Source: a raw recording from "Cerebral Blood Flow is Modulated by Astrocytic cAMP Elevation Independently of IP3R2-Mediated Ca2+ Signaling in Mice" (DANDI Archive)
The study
Astrocytes wrap the brain's blood vessels. The authors ask whether a rise in astrocyte cAMP changes vessel diameter, and whether that needs calcium release through IP3R2. In test mice, cortical astrocytes carry bPAC, a bacterial enzyme that makes cAMP under blue light.

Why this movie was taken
It is one of many recordings and belongs to the control group compared with bPAC mice. A female C57BL/6j mouse, 10 weeks old, under ketamine-xylazine, received a 1 s blue pulse at 14.2-15.2 s; the even flash then is light leaking into the camera. Somatosensory cortex is seen from above with a one-photon macroscope. Left: fluorescence of a red astrocyte calcium indicator, brighter when calcium rises; vessels are dark and single cells are not resolved. Right: smoothed brightness change from the first 14 s, mid-grey for none, black -20%, white +20%. Blood volume, movement and bleaching also alter brightness; motion and bleaching are uncorrected. The clip is an excerpt, 0-89.4 s, 150 frames about 0.6 s apart, each averaging three raw frames. No spatial scale is recorded; the view may be rotated or mirrored.

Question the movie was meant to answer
Without bPAC, does brightness over cortex or vessels change around the blue pulse and, if so, when and where?

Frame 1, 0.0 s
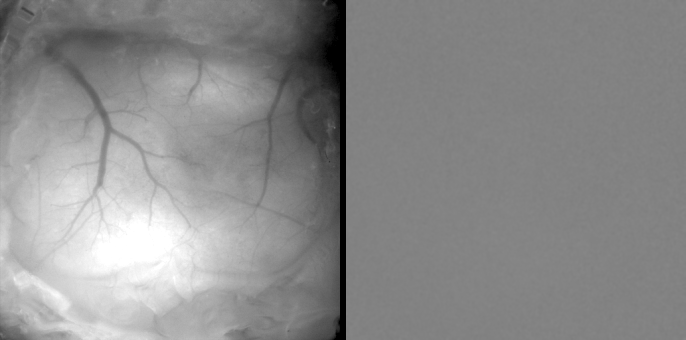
Astrocytes fill this patch of somatosensory cortex and press their endfeet against its vessels, where they can influence the smooth muscle and pericytes that set vessel diameter. In other work, Gq-coupled receptors raise astrocyte calcium by releasing it from the endoplasmic reticulum through IP3R2, while cAMP is a separate messenger made by adenylyl cyclases; whether cAMP acts on vessels through that calcium store is the study's question. This control mouse lacks bPAC, so the coming blue pulse should make no cAMP through that enzyme. Any response would instead point to light itself, heating, spontaneous activity or a recording effect.

The calcium indicator gives a pooled astrocyte signal, against which surface vessels stand out dark because blood carries no indicator and haemoglobin absorbs light. Tapering branches join thicker trunks that run toward a broad dark band at the cortical edge, probably veins draining to a sinus. The brightest patch need not have higher calcium, since expression and illumination also vary.

The tissue is at rest: the change map is almost uniformly mid-grey, with no calcium wave and no vessel outlines that would suggest dilation or movement. Ketamine-xylazine probably contributes to this quiet, since anaesthesia suppresses astrocyte calcium signalling in other studies.

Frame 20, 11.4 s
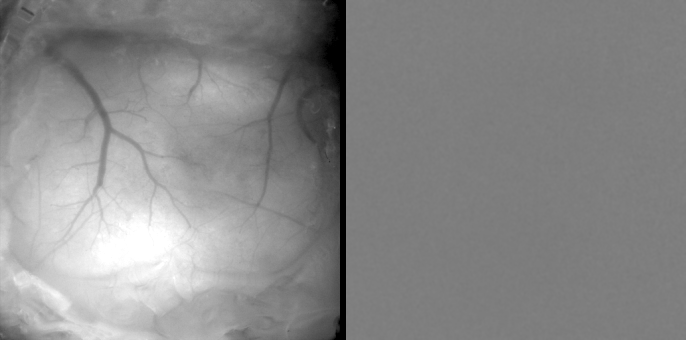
The astrocytes and vessels stay at rest up to the eve of the blue pulse. The indicator reports no local calcium rise and no spreading wave, and the vessel branches keep their course and apparent width, with no outlines in the change map that would suggest dilation, constriction or brain movement. Small events in single endfeet or fine processes could still be occurring, because this view pools many cells.

The only trend is a very slight, even dimming, about a percent or so, over both parenchyma and vessels. Its uniformity suits indicator bleaching or lamp drift better than astrocyte signalling, which would probably be patchy; a small global fall in calcium or rise in blood volume cannot be excluded.

This sets the baseline for the control: because the dimming began before any blue light, a similar slow decline after the pulse would not by itself be a response to it.

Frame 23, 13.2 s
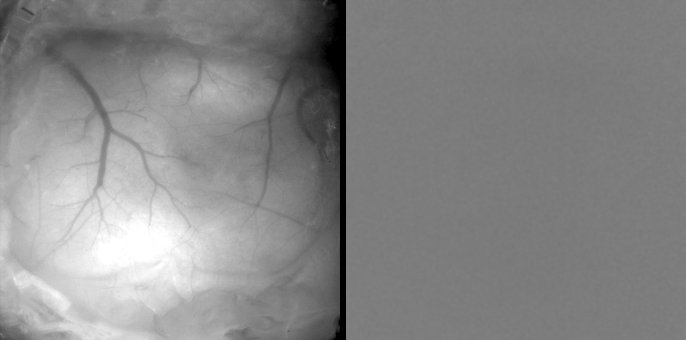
The astrocytes and vessels did not visibly change in the last second before the blue pulse. The calcium indicator stays within about a percent or two of baseline, with no local rise and no wave passing between astrocytes, and the vessel branches keep their width and position.

The faint overall dimming continues. It may be marginally deeper over the cortex near the upper vessel branches, but the difference is close to the frame-to-frame noise and follows no vessel, so it is not evidence of dilation or of a local fall in calcium. Bleaching or lamp drift remains the likeliest cause, though a slow change in blood volume would look similar.

The tissue therefore enters the pulse without a calcium or vascular event already under way that could later be mistaken for a light response.

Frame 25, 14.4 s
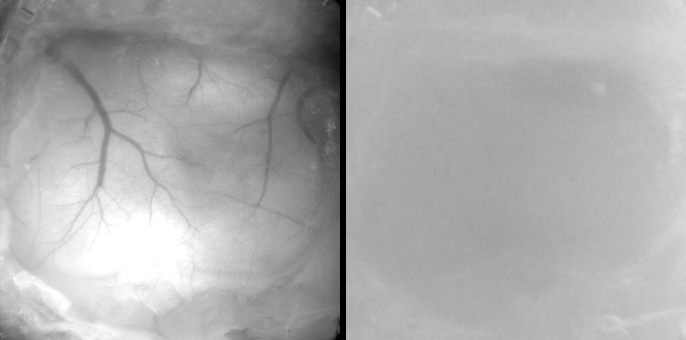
The blue pulse has reached the cortex, but neither the astrocytes nor the vessels show a response that can be separated from the light itself. Brightness jumps by about 7% over the exposed cortex and more over the surrounding rim, all at once, with no origin or spreading front. The faint rise at 13.8 s fits an averaged frame that caught the pulse's start. Astrocyte calcium release through IP3R2 typically builds over seconds in other work and would not favour the non-cortical margin, so leaked light is much the better explanation.

The vessel branches keep their course and apparent width and leave no outlines in the change map, arguing against obvious dilation, constriction or movement. A small brighter spot near the upper vessels appears with the flash; it is probably local scatter, though a focal calcium rise cannot be excluded until the light ends. A small calcium change elsewhere could also be hidden, so the frames after the pulse must provide the test.

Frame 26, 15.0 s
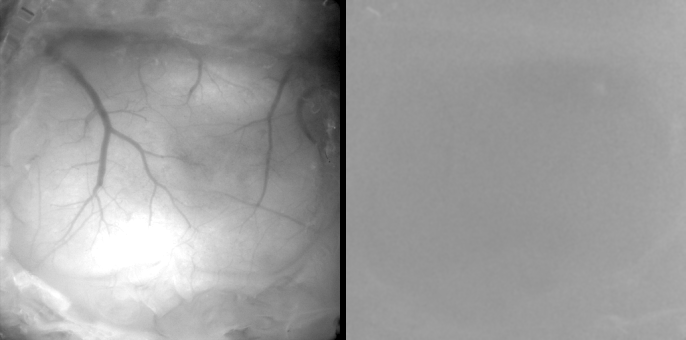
The astrocytes still show no calcium response of their own as the blue pulse nears its end. The added brightness falls from about 7% to about 4% over the cortex, and falls across the non-cortical rim too, within one 0.6 s frame and with no retreating front. An averaged frame that includes the end of the pulse would look like this, whereas astrocyte calcium transients in other studies usually take seconds to decay.

The small bright spot near the upper vessels fades along with the rest, by about half, and does not grow or spread. This strengthens the case for local scatter over a focal calcium release. Blue light can also briefly brighten some red calcium indicators without any change in calcium, so a small contribution of that kind remains possible.

The vessel branches hold their course and apparent width and show no clear dilation or constriction, although a vascular response could need several more seconds. The first fully dark frames will show whether anything outlasts the light.

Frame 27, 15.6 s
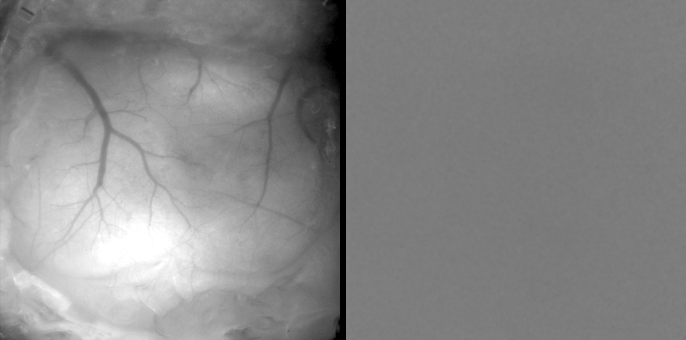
With the blue light off, the astrocytes are back at their pre-pulse state and carry no calcium rise out of the pulse. The indicator drops from about 4% above baseline to within about a percent below it, in cortex and rim together, which matches the slight dimming already under way before the light. Calcium that had been released into the cytosol would have to be pumped back into the endoplasmic reticulum or out of the cell, which in other work usually takes seconds, so an even loss within 0.6 s fits leaked light.

The small bright spot near the upper vessels has vanished too, making a lasting focal calcium release there unlikely. Any light-induced brightening of the indicator itself has also gone or is too small to see.

The vessels keep their width and position, without outlines in the change map. This excludes only an obvious immediate response; slower calcium or smooth-muscle changes could still follow.

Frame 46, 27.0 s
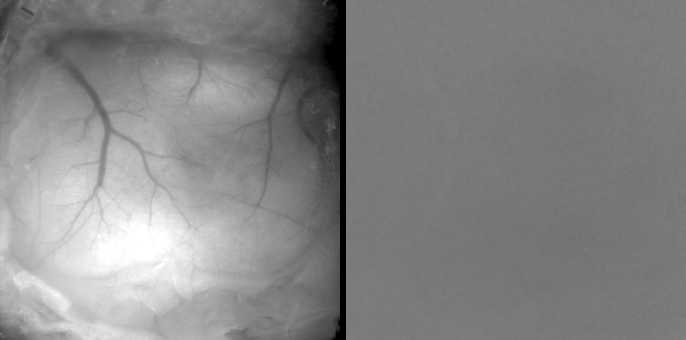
In the 12 s after the pulse, the astrocytes show no delayed calcium rise. The indicator instead drifts down slowly to about 1.2% below baseline, with no origin or travelling front. Store release through IP3R2 or a spreading wave would have had time to build here, so a large, delayed response to the light alone is now unlikely, although small events in fine processes would still be missed.

The dimming is becoming uneven, reaching about 1.4-1.7% around the upper vessel branches and in the lower middle. Cortex slipped about 0.3% relative to the rim between 15.6 and 18.6 s, then followed the slow drift. Blue light alone can relax arteriole muscle in mice without opsins (PMC5290324), and more blood would dim the cortex, but a change this small, on a decline that began before the pulse, does not establish it. Bleaching or a small calcium fall could also contribute.

The left trunk becomes faintly paler than the tissue beside it at about 18-20.4 s, loses this by 22-23 s and regains it by 27 s. Its contrast wavered almost as much before the pulse, so the link to light is unproven. Bleaching cannot reverse; a brief change in blood volume or oxygenation probably contributes. The vessels keep their apparent width, so neither clear dilation nor constriction has followed the pulse.

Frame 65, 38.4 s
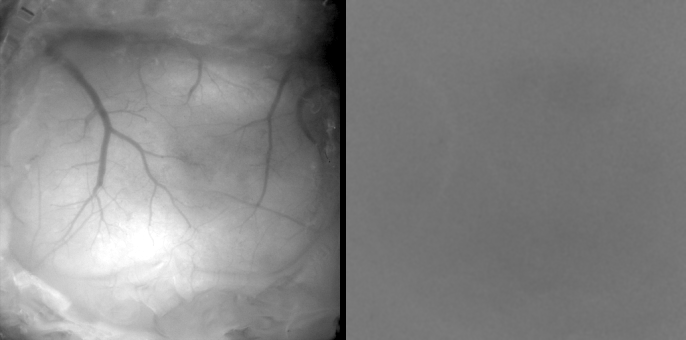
The astrocytes remain without a calcium rise 23 s after the blue pulse, and their pooled indicator signal keeps sinking slowly, to about 2% below baseline over much of the cortex. The fall is gradual, with no onset or moving front. The non-cortical rim dims less, by about 1.2%, so lamp drift alone no longer explains it. Bleaching of the indicator in tissue probably contributes.

The dimming beside the upper vessels has become a more distinct, diffuse patch, about 2.5% below baseline. The lower-middle patch, about 2.7% down, overlaps the cortex that was brightest at rest, as bleaching would predict where excitation light is strongest. The upper patch is only moderately bright at rest, so a local rise in blood volume or a small fall in astrocyte calcium could add to bleaching there.

The large left trunk, and perhaps its side branch, shows a faint paler trace that varies in clarity. It lacks the paired bright and dark edges expected from sideways movement. Less bleachable indicator over the lumen could explain its slow growth, though not its wavering; slight narrowing or a change in haemoglobin absorption remains possible. The vessels' visible width is unchanged.

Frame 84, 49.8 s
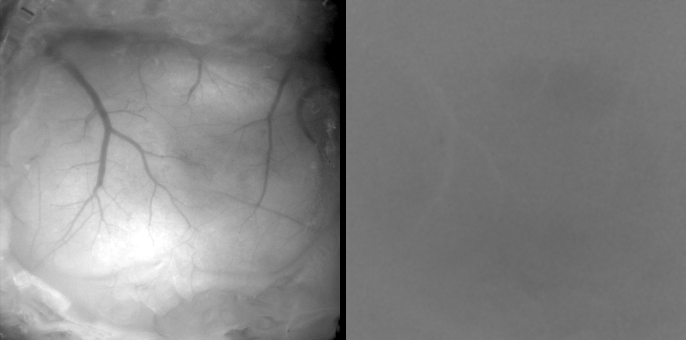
The astrocytes still show no calcium rise 35 s after the pulse. Their pooled signal has sunk only slightly further, to about 2.5% below baseline over much of the cortex and 3-3.3% in the diffuse patches around the upper vessels and in the lower middle. These patches deepen in place without spreading, which suits bleaching, with slow blood-volume change or a small calcium fall still possible.

The paler vessel trace is now clearer along the left trunk and its side branch, and faintly along the upper and right vessels. It did not build steadily: it weakened to about half at 40-43 s, then returned. Bleaching cannot reverse like that. During the fade the left trunk, its side branch and the right vessel darken along their lumens relative to the tissue, with no paired edges and no measurable sideways movement, so a brief increase in haemoglobin absorption, from more blood or less oxygen, is the likeliest cause. Focus is a weaker candidate, because landmarks on the rim do not sharpen at the same time. Slow spontaneous vasomotion upstream, or passive filling of veins, could produce it. Trunk width is unchanged to within about 1%, and nothing here is timed to the pulse.

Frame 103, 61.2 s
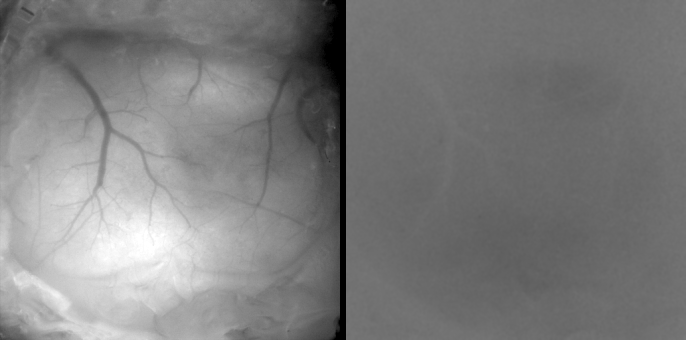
The astrocytes show no calcium rise 46 s after the pulse. Their pooled signal sinks only slightly further, to roughly 3-4% below baseline over much of the cortex. The patches around the upper vessels and in the lower middle deepen in place, without an edge that advances from cell to cell, so bleaching with some slow blood-volume change still fits best.

The paler trace along the left trunk and its side branch weakens by 53.4 s, is down by more than half at 54-55.2 s, then returns by 57.6 s. This is the deepest of three fades, after those near 22-23 and 40-43 s, and it strengthens the case for a reversible cause. Again the trunk and right vessel darken along their lumens without sideways shift, which suits a brief rise in blood volume or a fall in its oxygenation. Spontaneous vasomotion could change blood volume this slowly, as in other cortical studies, but unequal gaps of about 18 and 13 s do not establish a rhythm, and a small focus change cannot be wholly excluded.

Apart from the fades, the left trunk is becoming very slightly narrower, by about 1.5% since baseline. That is too little to see and close to what uneven signal loss might mimic. Neither the fades nor the narrowing is tied to the pulse.

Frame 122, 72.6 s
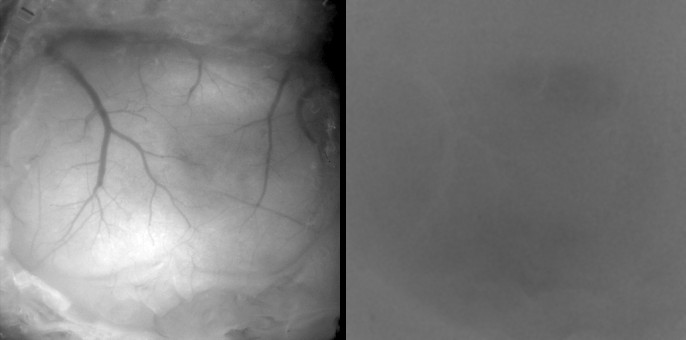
The astrocytes still show no calcium rise 57 s after the blue pulse. Their pooled signal falls to about 4-5% below baseline over much of the cortex, mostly between 63 and 70 s, with no abrupt step or travelling front. The rim dims over the same seconds, by less, so part of this quicker decline is common to the whole view and is probably lamp output. The patch around the upper vessels deepens in place on both sides of a vessel branch that stays paler, so the surrounding tissue is losing more signal than the vessel. Indicator bleaching in that tissue probably contributes, while blood-volume change or a small calcium fall remains possible.

The paler trace along the left trunk and its side branch is strong at 63-64 s and weakens by about a third by 71-72.6 s, a shallower fade than those before. It follows the last one by about 17 s, against roughly 18 and 13 s earlier, so the changes recur without keeping a regular beat. Irregular vasomotion or passive changes in venous blood would fit. The vessels keep their visible width and course, and nothing dates to the pulse.

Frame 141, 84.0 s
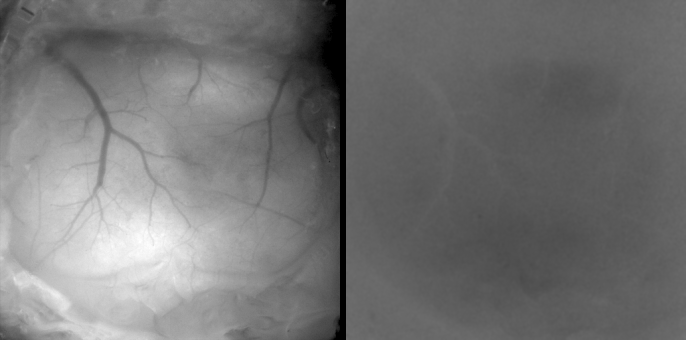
The astrocytes still show no calcium rise 69 s after the blue pulse. Their pooled signal sits near 4.7% below baseline until 77.4 s, then drops by about 0.7% within one frame at 78.0 s and settles near 5.8% below by 80 s. The first drop appears almost equally in cortex and in the non-cortical rim, so a fall in lamp output or camera signal explains it better than calcium, blood or bleaching. A small, slower part is larger around the upper vessels than elsewhere and may include blood volume. No front crosses the tissue, and the patches around the upper vessels and in the lower middle stay where they are.

The left trunk and its side branch waver and become clearer by 82-84 s, with weaker traces along the upper and right vessels. Their contrast does not jump at 78.0 s, which again argues against a sudden vascular event. Because several vessels share the paler pattern, a common cause is likely: tissue losing more indicator signal than the lumen, modulated by blood-volume changes. If the trunks are veins, as suspected, their sparse smooth muscle makes active narrowing less likely than passive volume change. Their visible width and course are unchanged, and nothing here is timed to the pulse.

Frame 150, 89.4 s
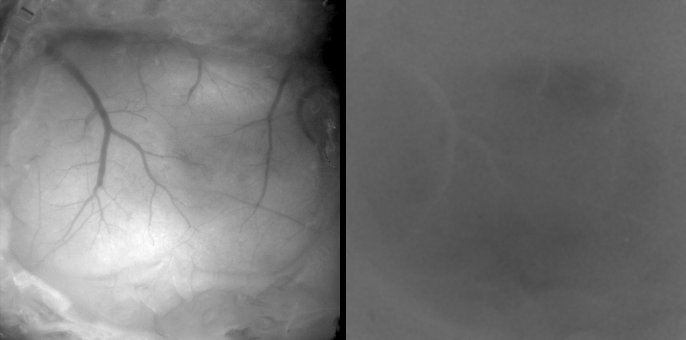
The astrocytes end the clip without a visible calcium rise, 74 s after the blue pulse. Their pooled signal lies about 6% below baseline over much of the cortex and about 7-7.5% below in the two diffuse patches, which stay in place. Indicator bleaching remains the simplest main cause, since the decline began before the pulse and cortex that was brighter at rest has generally dimmed more; the view-wide drop at 78 s was probably lamp or camera.

The left trunk, its side branch and the upper vessel stay faintly paler than the surrounding tissue throughout the last 5 s, with only small wavering. Greater signal loss in tissue than over the lumen fits this. The left trunk also measures about 2% narrower than at baseline, a change that grew gradually with no onset at the pulse, so a slight loss of venous blood volume may contribute, although uneven signal loss can mimic part of it. Vessel course is unchanged.

In this control, then, the only abrupt change linked to the pulse is the flash itself, best explained by leaked light. Without bPAC, the pulse evoked no obvious astrocyte or vascular response, but small endfoot events, subtle diameter changes or a slow response hidden in the drift cannot be excluded from this one recording.

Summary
Astrocytes wrap cortical vessels with endfeet and can influence the mural cells that set vessel diameter. Calcium released through IP3R2 and cAMP are separate messengers that might act there. This control mouse has no bPAC, so blue light should not make cAMP through that enzyme.

From 0 to 13.2 s the astrocytes' pooled calcium signal was quiet apart from a slight, even dimming, and the vessels held their width. At 14.4 s brightness jumped by about 7% over cortex, and more over the non-cortical rim. It fell to about 4% by 15.0 s and was back on the pre-pulse trend by 15.6 s, as leaked light would be.

No calcium rise or travelling front followed. The signal sank to about 1.2% below baseline at 27.0 s, 3-4% at 61.2 s and 6% at 89.4 s, deepest in two fixed patches. Bleaching probably dominates, but an abrupt drop of about 0.7% at 78.0 s, shared by cortex and rim, was probably lamp or camera. Several vessels became faintly paler than the surrounding tissue, with fades along the left trunk near 22-23, 40-43 and 54-55 s and a shallower one near 72 s. The trunk narrowed gradually by about 2%, too little to see.

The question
Brightness changed abruptly around the pulse only while the light was on, across cortex, vessels and rim together (14.4-15.0 s), and the change was gone at 15.6 s. That timing and its presence outside cortex point to leaked light rather than astrocyte calcium. In a bPAC mouse from the same dataset, given a longer 3 s pulse, cortical signal passed 40% and stayed near 39% just after the light ended, so this view can report a large response. Four other control recordings showed the flash without such a rise.

The later changes here, a slow dimming of cortex and paler vessel traces, have no clear onset tied to the pulse, and the dimming began before it (11.4-13.2 s). Cortex did slip about 0.3% relative to the rim by 18.6 s and the trunk trace first became clear at 18-20.4 s. Blue light alone can dilate arterioles in mice without opsins (PMC5290324), but most of the slip fits the existing drift and the other controls do not repeat it consistently.

The movie answers clearly for large, lasting or spreading responses: none is visible (15.6-89.4 s). It answers only partly for small ones. Events hidden by the flash, single-endfoot calcium, slight diameter changes or a slow response within the drift could be missed, and this is one animal and one recording.

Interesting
1. The left trunk's paler trace fades near 22-23, 40-43, 54-55 and, weakly, 72 s, then returns. In the clearest fades its side branch and the right vessel darken along their lumens too, without sideways movement. More blood or less oxygen in probable veins fits better than bleaching or motion. My confidence is high that the fades are real, moderate that they are vascular and low for any rhythm. Haemoglobin reflectance at two wavelengths, a plasma dye and respiration would separate these.

2. Cortex that is brighter at rest generally dims more, and the lower-middle patch overlaps the brightest cortex, as light-driven bleaching predicts. The patch around the upper vessels dims more than its moderate brightness would suggest, so local blood volume or a falling calcium level may add there. The pattern is clear, the cause of the upper patch uncertain. A calcium-insensitive red fluorophore in astrocytes, with haemoglobin imaging and varied lamp power, would test it.

3. No spontaneous astrocyte wave appears in 89 s. Anaesthesia dampens astrocyte calcium in other studies (PMC8172593), but pooling could hide small events and indicator responsiveness is unproven in this mouse. My confidence is high for the absence of large waves and low for true silence. Imaging the same mouse awake, with two-photon resolution and an air puff or noradrenergic agonist as a positive control, would decide.

